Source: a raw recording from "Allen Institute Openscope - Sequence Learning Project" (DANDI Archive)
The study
Head-fixed mice on a running wheel passively watch three 2 s natural movie clips (A, B, C) while two-photon microscopy images four visual cortical areas at two depths each. It asks whether cortical neurons come to predict a learned sequence, and whether this is common to several areas.

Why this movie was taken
It is one of many recordings, not chosen for what it shows. It is a training-session excerpt, repeats 89-99 of 500 of A-B-C, about 9 min in, with one earlier training session on record. Awake male mouse 695164, 142 days old, Cux2-CreERT2;Camk2a-tTA;Ai93; lateromedial visual cortex (LM), 247 µm deep. GCaMP6f in upper-layer excitatory neurons brightens when a cell fires. Left: fluorescence, fixed contrast. Right: same field as dF/F against each pixel's median in this clip, 0% black to +50% white; flickering speckle is noise. There are 142 frames over 59.32 s, about 0.42 s apart, each averaging 4 raw frames; pixels 1.2 µm. Clips run back to back: C at 0.8 s, A 2.8, B 4.8, and so on. The wheel record gives 0 cm/s until 15 s, then running, with a near-stop at 36-39 s. Averaging and smoothing blur brief events; the authors corrected motion, but residual movement may remain.

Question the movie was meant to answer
Which cells, if any, change brightness, when, and is this related to the clips or to running?

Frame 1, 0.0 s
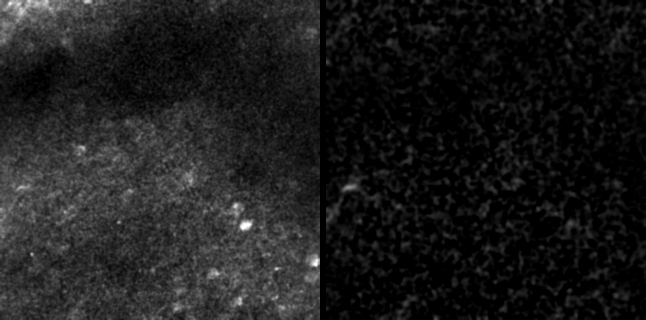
This is a sheet of layer 2/3 excitatory neurons in the lateromedial visual area, which receives strong input from primary visual cortex and sends signals back to it. When one of these neurons fires, calcium enters through voltage-gated channels and binds GCaMP6f, which brightens quickly and fades over several tenths of a second. In mouse visual cortex generally, firing is sparse: each cell answers particular image features, and running often raises its gain through arousal-linked neuromodulators and local inhibitory circuits. The test here is whether cells follow the repeating clips, the coming bouts of running, or neither.

At this moment clip B is ending, the mouse is still, and the population is mostly quiet, with dF/F little above speckle almost everywhere. The exception is one small, elongated structure near the field's edge, brighter than its own median and also visible in the fluorescence; it is probably part of an active cell or a process, though one frame cannot exclude slight tissue movement. The brightest compact cells barely appear in dF/F, so their brightness is near their usual level, perhaps from high indicator expression or resting calcium, and not a new burst. The dim band across the upper field is probably the shadow of an overlying blood vessel, which would hide activity there.

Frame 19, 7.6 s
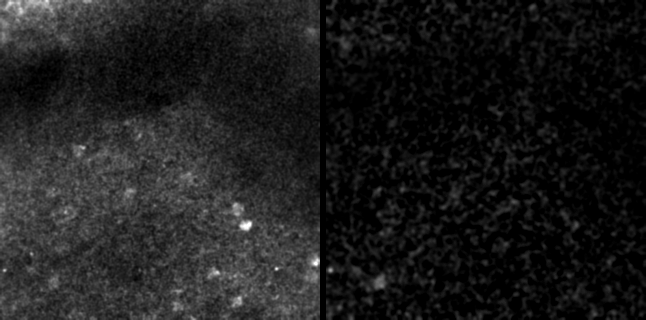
Single layer 2/3 neurons fire briefly, in small groups or alone, while the mouse stands still, so running cannot explain these transients. At 2.9 s, as C gives way to A, a soma at the upper corner passes the 50% dF/F ceiling, and the elongated structure brightens again with other short neurites; the soma is nearly down by 3.8 s. A central cell saturates by 4.6 s, 1.8 s into A, stays high at 5.0 s and falls to under a fifth of that by 5.5 s, consistent with a short burst followed by calcium clearance and GCaMP6f unbinding. It began before B, so B onset cannot have caused it; a late-A feature or chance could. Its neighbours stay put and quiet, which argues against tissue movement.

About 1 s into B (5.9 s), the brightest cell, one near it and a soma at the upper edge rise together by 20–25%.

Now, 0.8 s into C, a cell near the lower corner is modestly active, as it was weakly 0.5 s into the previous C. That is a hint of clip preference, but two weak responses cannot establish it.

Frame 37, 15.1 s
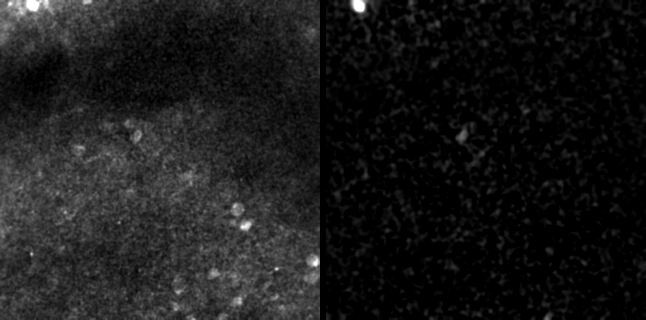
The neurons keep firing in isolated events, but some now return at the same point of a clip. The brightest cell, which rose by about 20% at 5.9 s, fires more strongly at 8.8 s at the C-to-A change and is down by 10.1 s, so its high resting signal does not prevent a clear transient. At 12.2 s, 1.4 s into B, another lower-edge cell passes the dF/F ceiling with a dendrite lit; at 12.6 s its soma is still high while a long, thin neurite lights up beside the brightest soma. That soma stays quiet, so the neurite is probably a passing dendrite or axon of another cell, though a local dendritic event is possible.

The lower-corner cell brightens by about 20% at 13.5 s, 0.7 s into C: a third consecutive C, strengthening the hint of clip preference.

The upper-corner soma that fired at 2.9 s is strongly active again. It was already bright at 14.7 s, around the C-to-A change and before the wheel record leaves zero, so running did not start this response; it was silent at the change in between. A ring-shaped soma in mid-field is weakly active too. The rest stay quiet, so there is no population-wide arousal response yet.

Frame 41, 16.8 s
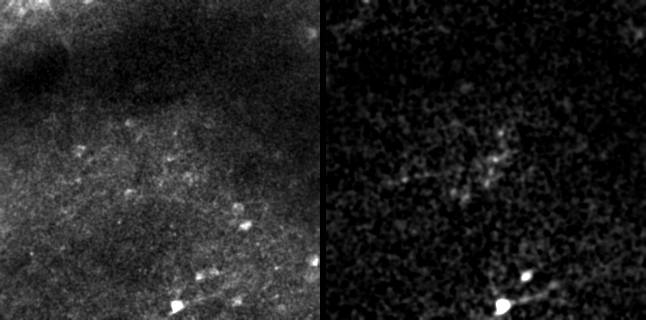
One layer 2/3 neuron fires a strong burst about 1.4 s into running. Its soma near the lower edge, quiet at 16.0 s, exceeds the dF/F ceiling at 16.4 s with several dendrites lit. This fits action potentials propagating back into the dendrites and opening calcium channels there. By 16.8 s the soma is still saturated, but most of its dendrites have faded, as expected if thin dendrites clear calcium faster.

A compact spot above this cell, already raised at 16.4 s, saturates at 16.8 s as beaded patches light up in mid-field and diffuse fluorescence rises by about 8% across nearly the whole field. Small resting structures keep their contrast, so a focus shift large enough to create these signals is unlikely; the simpler reading is a brief wave of activity in neurites and neuropil together with a second active cell. Running onset may have contributed, but the timing late in A leaves clip and running confounded. The mid-field ring was back near baseline by 16.0 s and the upper-corner cell largely so, so neither shows sustained arousal.

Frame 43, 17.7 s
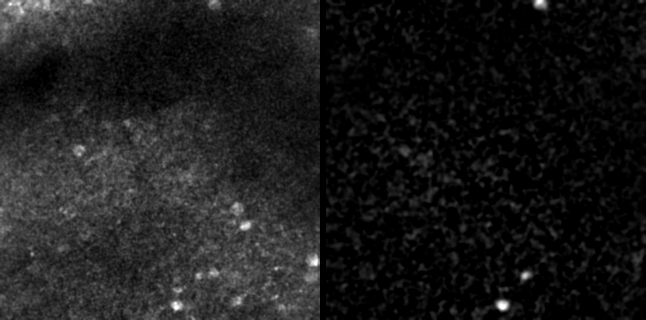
The two neurons near the lower edge are now recovering from their bursts. Both the cell with the lit dendrites and the compact spot above it still exceeded the dF/F ceiling at 17.2 s and have dimmed by 17.7 s, though neither is back to baseline. This gradual fall fits calcium extrusion and GCaMP6f unbinding, so the signal now visible in B is probably mostly left over from late A. The spot is soma-sized and fades much like its neighbour, which makes it most likely a second active cell. The mid-field beads had faded by 17.2 s, and the field-wide rise in diffuse signal has dropped from about 8% to 3%, so the neuropil activity near running onset was brief.

A soma lights up at the upper edge, 0.9 s into B, having been dim at 17.2 s. The same place brightened about 1 s into B at 5.9 s, when the mouse stood still, which hints at clip drive. Other cells hold their positions, so sideways movement is unlikely. After 2.7 s of running, most cells remain quiet: there is no lasting population-wide rise.

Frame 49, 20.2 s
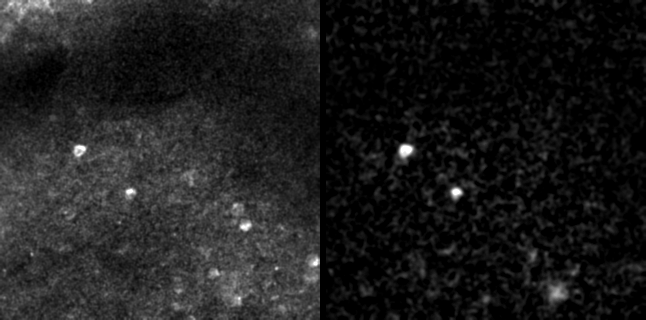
The layer 2/3 population keeps passing activity from cell to cell during running. At 18.1 s, 1.3 s into B, a soma near the lower edge exceeds the dF/F ceiling with a dendrite lit beside it. It is the cell that burst 1.4 s into B at 12.2 s, when the mouse stood still, so B is a better candidate than running for its drive. It is still saturated at 18.5 s and near baseline by 19.4 s, while the two earlier bursting cells finish recovering and the upper-edge soma fades.

The small central cell fires late in B, is quiet at 18.9 s, then fires more strongly at 20.2 s, 1.4 s into C. It also fired late in A at 4.6–5.0 s, and activity in three different clips argues against simple selectivity for any one, though all may contain similar features. A ring-shaped soma, faint at 19.8 s, bursts beside it; its dark centre fits GCaMP6f largely excluded from the nucleus. The diffuse glow near the lower edge is probably neuropil or an out-of-focus cell.

After 5 s of running, most cells remain quiet, so running is not driving a uniform increase.

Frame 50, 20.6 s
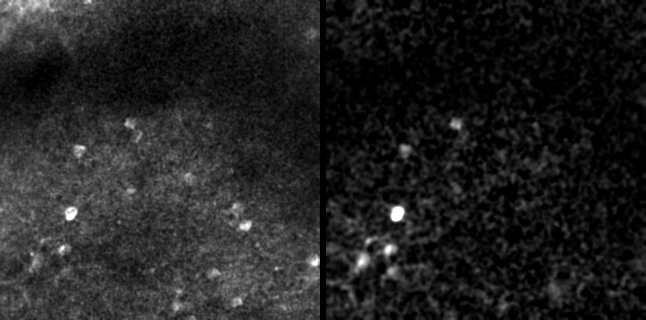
The layer 2/3 neurons hand activity to a new local group within about 0.4 s, late in C and 0.2 s before A. A ring-shaped soma that was quiet at 20.2 s now exceeds the dF/F ceiling. Beside it, a compact soma, an elongated patch and weaker pieces brighten together, and a separate soma farther up is modestly active. Diffuse fluorescence also stands about 10% above its usual level across the whole field, its highest in the movie so far, so neuropil is active well beyond this group. Shared input from a feature late in C could recruit such a cluster, but some pieces may be dendrites of one cell. A focus shift is less likely, because several resting cells elsewhere look unchanged.

The two earlier cells have stopped bursting: the ring-shaped one is still above baseline, while the small central one is nearly back, a normal fall for GCaMP6f after a short burst. The diffuse glow near the lower edge has largely faded too.

Running continues through both patterns, so it cannot alone explain the switch; only repeats of late C could test the clip.

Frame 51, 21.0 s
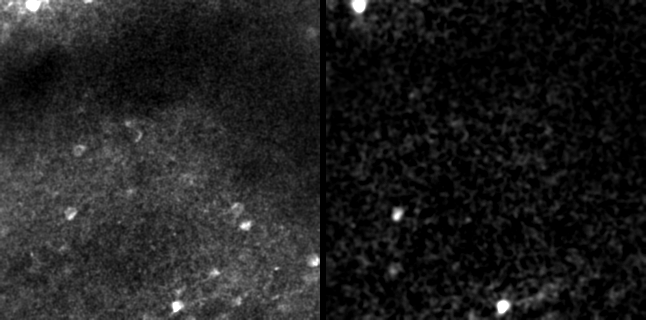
The layer 2/3 neurons switch again as A begins: two somata that were nearly quiet at 20.6 s, one at the upper corner and one near the lower edge, now exceed the dF/F ceiling, 0.2 s into A. The upper-corner soma is the cell that fired at the C-to-A changes at 2.9 and 14.7 s. Its first response came while the mouse stood still, so running is not needed; but it was silent at 8.8 s, and a frame averaged over about 0.4 s cannot separate A onset from the end of C. The lower-edge soma is the one that burst with lit dendrites late in the previous A.

The late-C group has stopped firing. Its ring-shaped soma stays well above baseline, fitting calcium clearance after a burst, while the compact soma and elongated patch have almost vanished within 0.4 s. That is quick, but the central cell fell about as fast after 5.0 s, so short firing can explain it; a small focus shift could add to it. Diffuse fluorescence is still about 8% up and beginning to fall.

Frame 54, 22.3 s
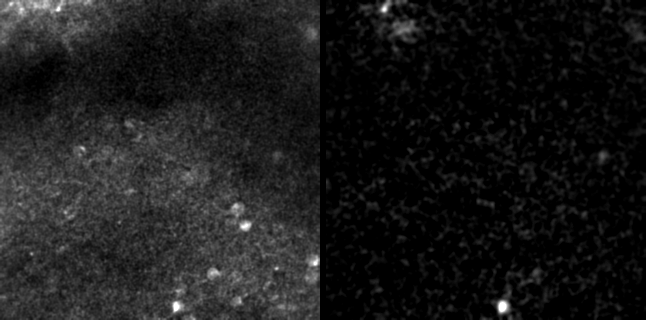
One layer 2/3 neuron near the lower edge holds a high calcium signal while its A-onset partner falls silent. Its soma stays above the dF/F ceiling from 0.2 to 1.5 s into A, but not evenly: the bright area shrinks at 21.5 s, then partly recovers at 21.9 s. A single decaying burst would only shrink, so the cell probably fired again during A. The upper-corner cell is at about half its peak at 21.5 s and near baseline by 21.9 s, a brief response like its earlier ones at the C-to-A change. The late-C ring-shaped soma also finishes recovering.

By 22.3 s, a compact spot near the upper edge has brightened beside a diffuse patch already faint at 21.9 s, perhaps a soma and nearby neuropil. The raised diffuse signal has returned to its usual level. Most cells stay quiet during continued running, again showing no lasting arousal response.

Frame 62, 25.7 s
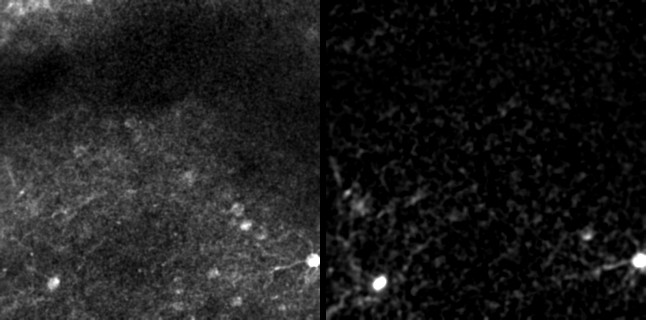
The layer 2/3 neuron near the lower edge fires again late in A, at 22.7 s, with its soma enlarged by saturation and several dendrites lit. This supports repeated firing through A over slow decay from one burst. It is the same cell, with the same dendrites, that burst late in A one cycle earlier, so a late-A feature may drive it. It then fades through B and is near baseline by 24.8 s, about 2 s later. That is slow for GCaMP6f, fitting a large calcium load or some continued firing in B.

C then recruits other neurons. The lower-corner soma starts to rise at 25.2 s and saturates by 25.7 s, 0.9 s into C. It is the cell that brightened weakly around this point of each earlier C, now more than twice as strongly, so C probably drives it and running may raise its gain. A normally bright edge cell bursts with a dendrite extending from it, fitting dendritic calcium entry.

A small soma near that edge cell is modestly active at both 22.7 and 25.7 s. Because extra neurites appear and a resting ring fades at 25.7 s, an axial shift may contribute to the weaker signals. Most cells stay quiet despite continued running.

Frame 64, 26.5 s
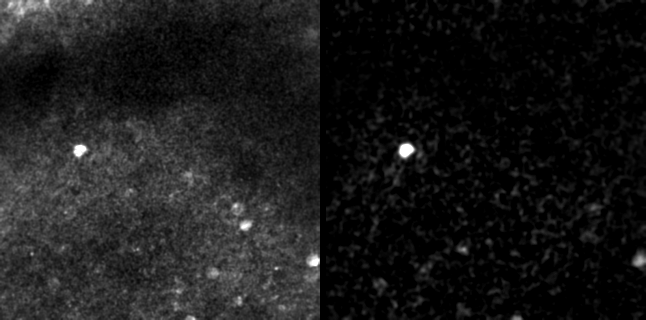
The layer 2/3 neurons pass activity to a new cell late in C. A ring-shaped soma left of mid-field, near baseline at 26.1 s, exceeds the dF/F ceiling at 26.5 s, 0.3 s before A. It was already visible in the same place, so a burst explains this abrupt rise better than a structure entering focus. It is the ring-shaped cell that burst 1.4 s into C at 20.2 s, so one cell has now fired late in two consecutive Cs, which points to a late-C feature, though anticipation of A is not excluded. The different cluster that filled the end of C last cycle does not reappear.

The two cells recruited earlier in C recover at different times. The lower-corner soma falls by 26.1 s and is nearly at baseline now. The edge cell stays saturated with its dendrite lit through 26.1 s, then dims, its soma still raised and its dendrite dark. This fits longer firing and faster calcium clearance in thin dendrites. The small soma near it also falls silent. Running continues, so it alone cannot explain these staggered responses.

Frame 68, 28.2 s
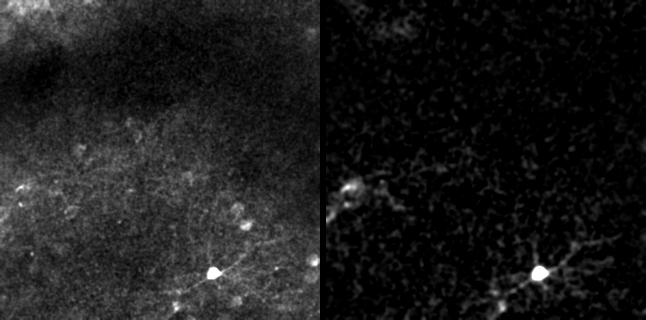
The layer 2/3 neurons cross from C into A with a brief response, fall nearly silent, then fire again late in A. The upper-corner soma exceeds the dF/F ceiling at 26.9 s, about 0.1 s into A, and is down to about a quarter of its peak by 27.8 s. The same cell has now fired at four of five C-to-A changes, the first while the mouse stood still, which makes clip drive likely. Averaging cannot separate A onset from late-C drive or anticipation. The neurites lit with it are dark by 27.3 s, and the late-C ring-shaped soma recovers.

At 28.2 s, 1.4 s into A, a lower-edge soma that was visible at rest saturates with dendrites lit on several sides, fitting a burst with dendritic calcium entry rather than a focus shift. It is not the cell that burst with lit dendrites in the two previous late As; that neighbour is only beginning to rise. The elongated structure near the opposite edge, active at 0.0 and 2.9 s, brightens again with neurites, perhaps part of another cell. The near-silence at 27.3–27.8 s came during running, so running alone does not sustain firing.

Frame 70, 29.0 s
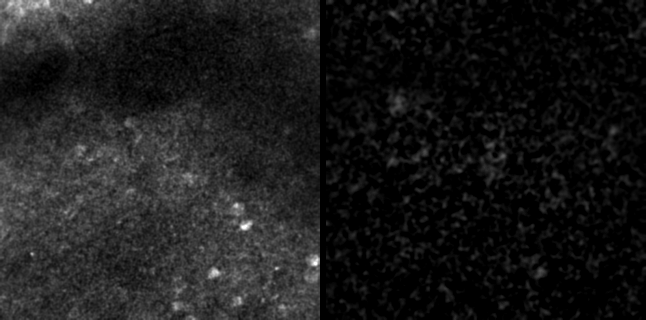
The layer 2/3 neurons end A with two neighbouring lower-edge cells firing in close sequence, then fall nearly silent as B begins. The cell with lit dendrites stays above the dF/F ceiling at 28.6 s while its dendrites go dark, again fitting faster calcium clearance in thin processes. A second soma just below it, only modestly active at 28.2 s, peaks at 28.6 s, 1.8 s into A. This second cell is the one that burst late in A at 16.4 s and again at 22.7 s, so it has fired late in three consecutive As, more weakly this time; a late-A feature probably drives it. The cell with lit dendrites has not fired strongly before.

By 29.0 s, 0.2 s into B, the first soma is only slightly raised and the second is near baseline, a fall of about 80% in one step for the first, suggesting short bursts. The elongated patch shrinks and vanishes too. Faint mid-field patches barely exceed the speckle. The mouse is still running through this quiet moment.

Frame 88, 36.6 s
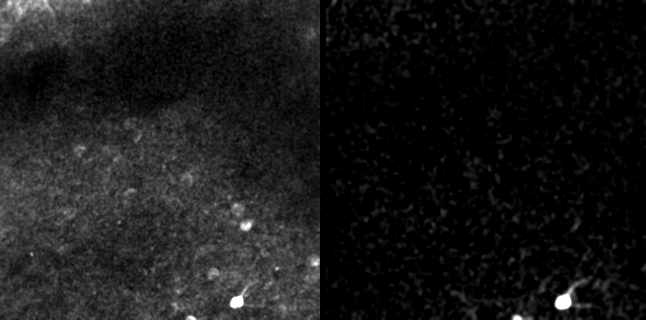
The layer 2/3 neurons keep passing activity between small groups through B, C and A, and several cells return at their earlier clip phase. Two upper-corner somata and a lower-edge cell are active at 30.3 s. The lower-corner soma saturates with radiating dendrites at 31.6 s, 0.8 s into C, the same cell and phase as in the previous C. The ring-shaped soma left of mid-field fires at 32.4 s, its third consecutive late C, though more weakly.

At 32.8 s the upper-corner soma saturates at the C-to-A change for the fifth time in six; frame averaging still hides whether late C or A onset starts it. It is separate from the late-B pair. A mid-field ring follows at 33.2 s, and the small central cell fires at 34.9 s.

At 36.2 s, 1.4 s into B, a lower-edge soma bursts, and by 36.6 s a thick dendrite is strongly lit, fitting strong firing with dendritic calcium entry. This cell also burst 1.3–1.4 s into B at 12.2 and 18.1 s, when the mouse was still and then running, so B explains it better than the mouse slowing down. A second cell fires at the field's edge. The rest of the field is quiet.

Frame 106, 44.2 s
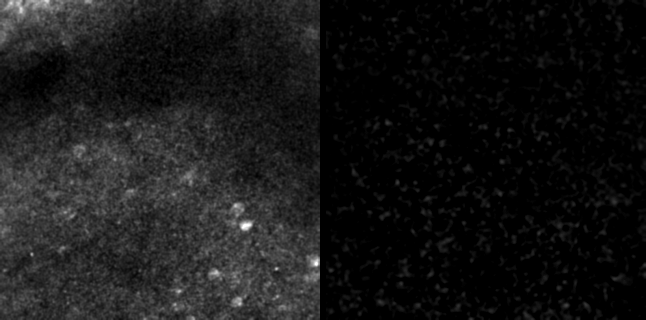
The layer 2/3 neurons go from one exceptional burst to only weak, scattered activity, and resumed running does not revive them. The lower-edge soma is still above the dF/F ceiling at 37.9 s, 1.1 s into C, but its thick dendrite is dark; by 39.1 s the soma is at baseline. This again fits faster calcium clearance in dendrites, and the signal seen in C may be left over from late B.

Several clip-linked cells now miss their cue. The lower-corner cell stays silent through two Cs, the late-C ring does too, and at 39.1 s the usual upper-corner soma is silent; the faint patch there belongs to a different cell. No lower-edge cell bursts late in A. Such failures fit the variable gain of responses to repeated movies known from primary visual cortex [PMC8397750], though small responses could also be missed. Instead, an elongated neurite-like patch and a small soma brighten modestly at 40.4 s. From 41.2 s, 0.4 s into B, the ring-shaped cell beside the brightest soma rises by about 25%, and the small soma is weakly raised again at 41.7 s.

Now, 1.4 s into C and during running, the population is quiet: neither the clip nor running recruits these cells every time.

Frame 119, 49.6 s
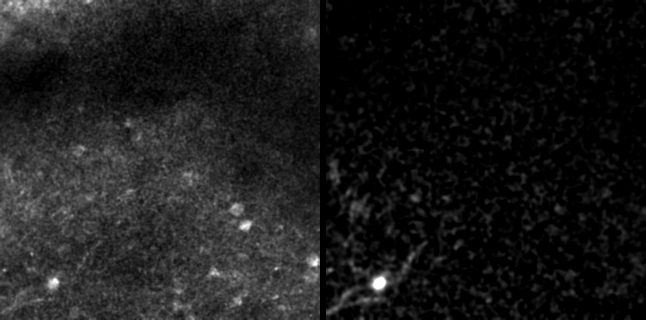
The layer 2/3 neurons break their quiet with separate bursts, most at clip phases where the same cells have fired before. At 45.0 s, 0.2 s into A, the upper-corner soma exceeds the dF/F ceiling, and it is back near baseline by 45.9 s. It has now fired at six of eight C-to-A changes, far more regularly than chance timing would give, though late-C drive and A onset remain unseparated.

B brings one clear response: at 47.5 s, 0.6 s into B, the ring-shaped cell beside the brightest soma rises by about 28%, as it did 0.4–0.8 s into the previous B. The rest of the field is nearly silent while the mouse runs.

At 49.6 s, 0.8 s into C, the lower-corner soma saturates with dendrites extending both ways, fitting a burst with dendritic calcium entry. It is the same cell that fired at this phase at 25.7 and 31.6 s, so after missing two cycles a feature early in C probably drives it again. Diffuse patches farther up brighten with it, where a patch also lit up in those two Cs; they may be an out-of-focus cell, its dendrites or neuropil.

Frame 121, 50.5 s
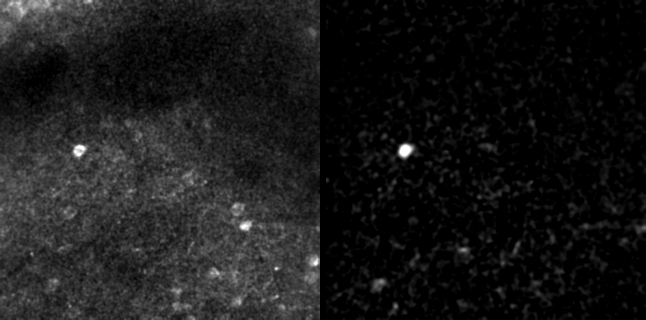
The layer 2/3 neurons pass activity from an early-C cell to a late-C cell. The lower-corner soma still exceeds the dF/F ceiling at 50.1 s with its dendrites already dark, and is only faintly raised by 50.5 s, fitting a short burst with faster calcium clearance in thin processes. The diffuse patch farther up grows at 50.1 s after those dendrites have faded and is gone by 50.5 s, so it was more likely a separate, out-of-focus cell or neuropil than part of that neuron. It also brightened in the Cs at 25.7 and 32.0 s, which suggests its own clip drive.

At 50.5 s, 0.3 s before A, the ring-shaped soma left of mid-field, near baseline at 50.1 s, saturates. It is the cell that fired late in C at 20.2, 26.5 and 32.4 s, so late-C drive gains support, with anticipation of A still possible, though it does not fire every cycle. A faint neurite appears beside the brightest soma. Most cells remain quiet.

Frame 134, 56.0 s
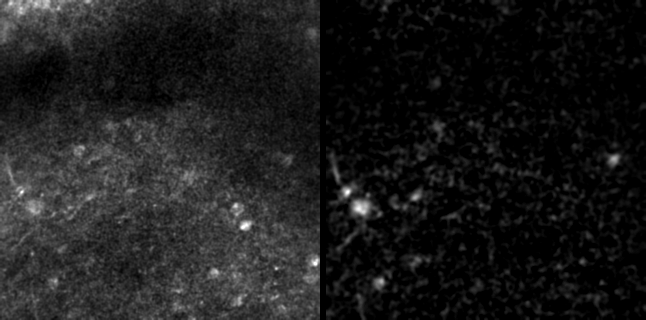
The layer 2/3 neurons fire at the start of A, burst once in B, then fire as a local group during C. At 50.9 s, as C gives way to A, the upper-corner soma saturates, its seventh response in nine such changes; it is still raised at 51.3 s, when the mid-field ring and a soma beside it are active. Late A brings no burst, but at 53.9 s, 1.0 s into B, the lower-edge cell that burst late in A at 28.2 s saturates with dendrites lit. Firing in a different clip argues against simple preference for A.

At 55.5 s, 0.6 s into C, the lower-corner soma again exceeds the dF/F ceiling, almost as strongly as last cycle; by 56.0 s it is recovering. Farther up, a soma, an adjacent compact spot and several neurites brighten together at 56.0 s. This soma lies where a diffuse patch brightened in the Cs at 25.7, 32.0 and 50.1 s, so the group is probably driven by C through shared input, or is one cell with its dendrites. Small resting structures keep their contrast, so an axial shift is not needed, though a slight one is not excluded.

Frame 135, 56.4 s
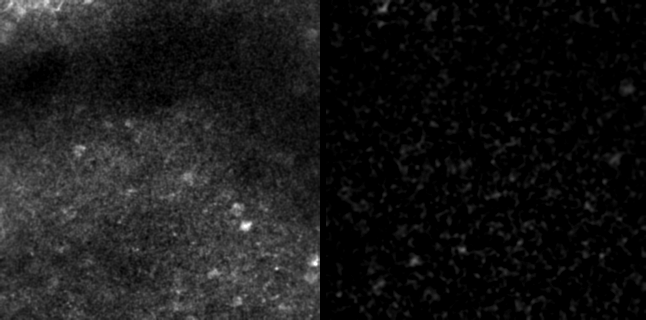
The layer 2/3 population falls almost silent 1.6 s into C. The bright soma, its compact neighbour, the neurites around them and the separate soma on the opposite side all drop to near the speckle within about 0.4 s. Such a fall is ordinary here: several cells, including the central one after 5.0 s and a lower-edge one after 53.9 s, lost about three quarters or more of their signal in one such step. A short, synchronous bout of firing that simply stopped is therefore enough, with fast calcium clearance and GCaMP6f unbinding. Small resting structures look equally sharp before and after, so there is no sign that the focal plane moved, although a shift too small to alter them cannot be excluded.

The lower-corner soma, which burst at 55.5 s, has also recovered to a faint trace. Both it and the group farther up have thus fired briefly in C as in earlier cycles, and the silence that follows comes during running.

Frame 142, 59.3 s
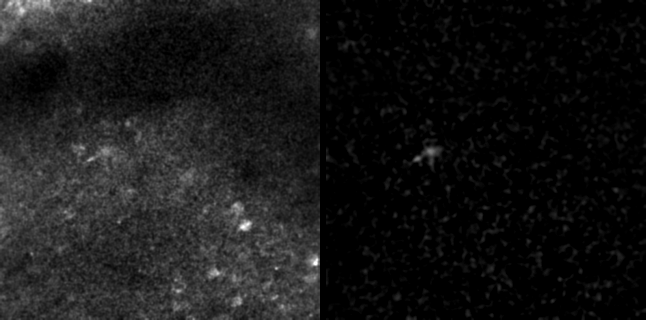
The layer 2/3 neurons stay nearly silent across the C-to-A change and through most of A, then show one small, local response that carries into B. The upper-corner soma does not fire at 56.8 or 57.2 s, so it has responded at seven of ten C-to-A changes, and no lower-edge cell bursts late in A.

At 58.5 s, 1.7 s into A, a small spot and a diffuse patch brighten left of mid-field. They form an elongated streak by 58.9 s, and at 59.3 s, 0.5 s into B, the patch outshines the spot. A similar streak appeared in the same place late in A at 40.4 s, so this is probably a dendrite with part of its soma, or an out-of-focus cell, perhaps driven by late A. The response is weak, at about 15% dF/F or less averaged over a cell-sized area, and a slight axial shift could alter its final shape.

Overall, cells fire sparsely and separately. Several return at the same clip phase far more often than chance timing would give, but none in every cycle, while running brings no lasting population-wide rise.

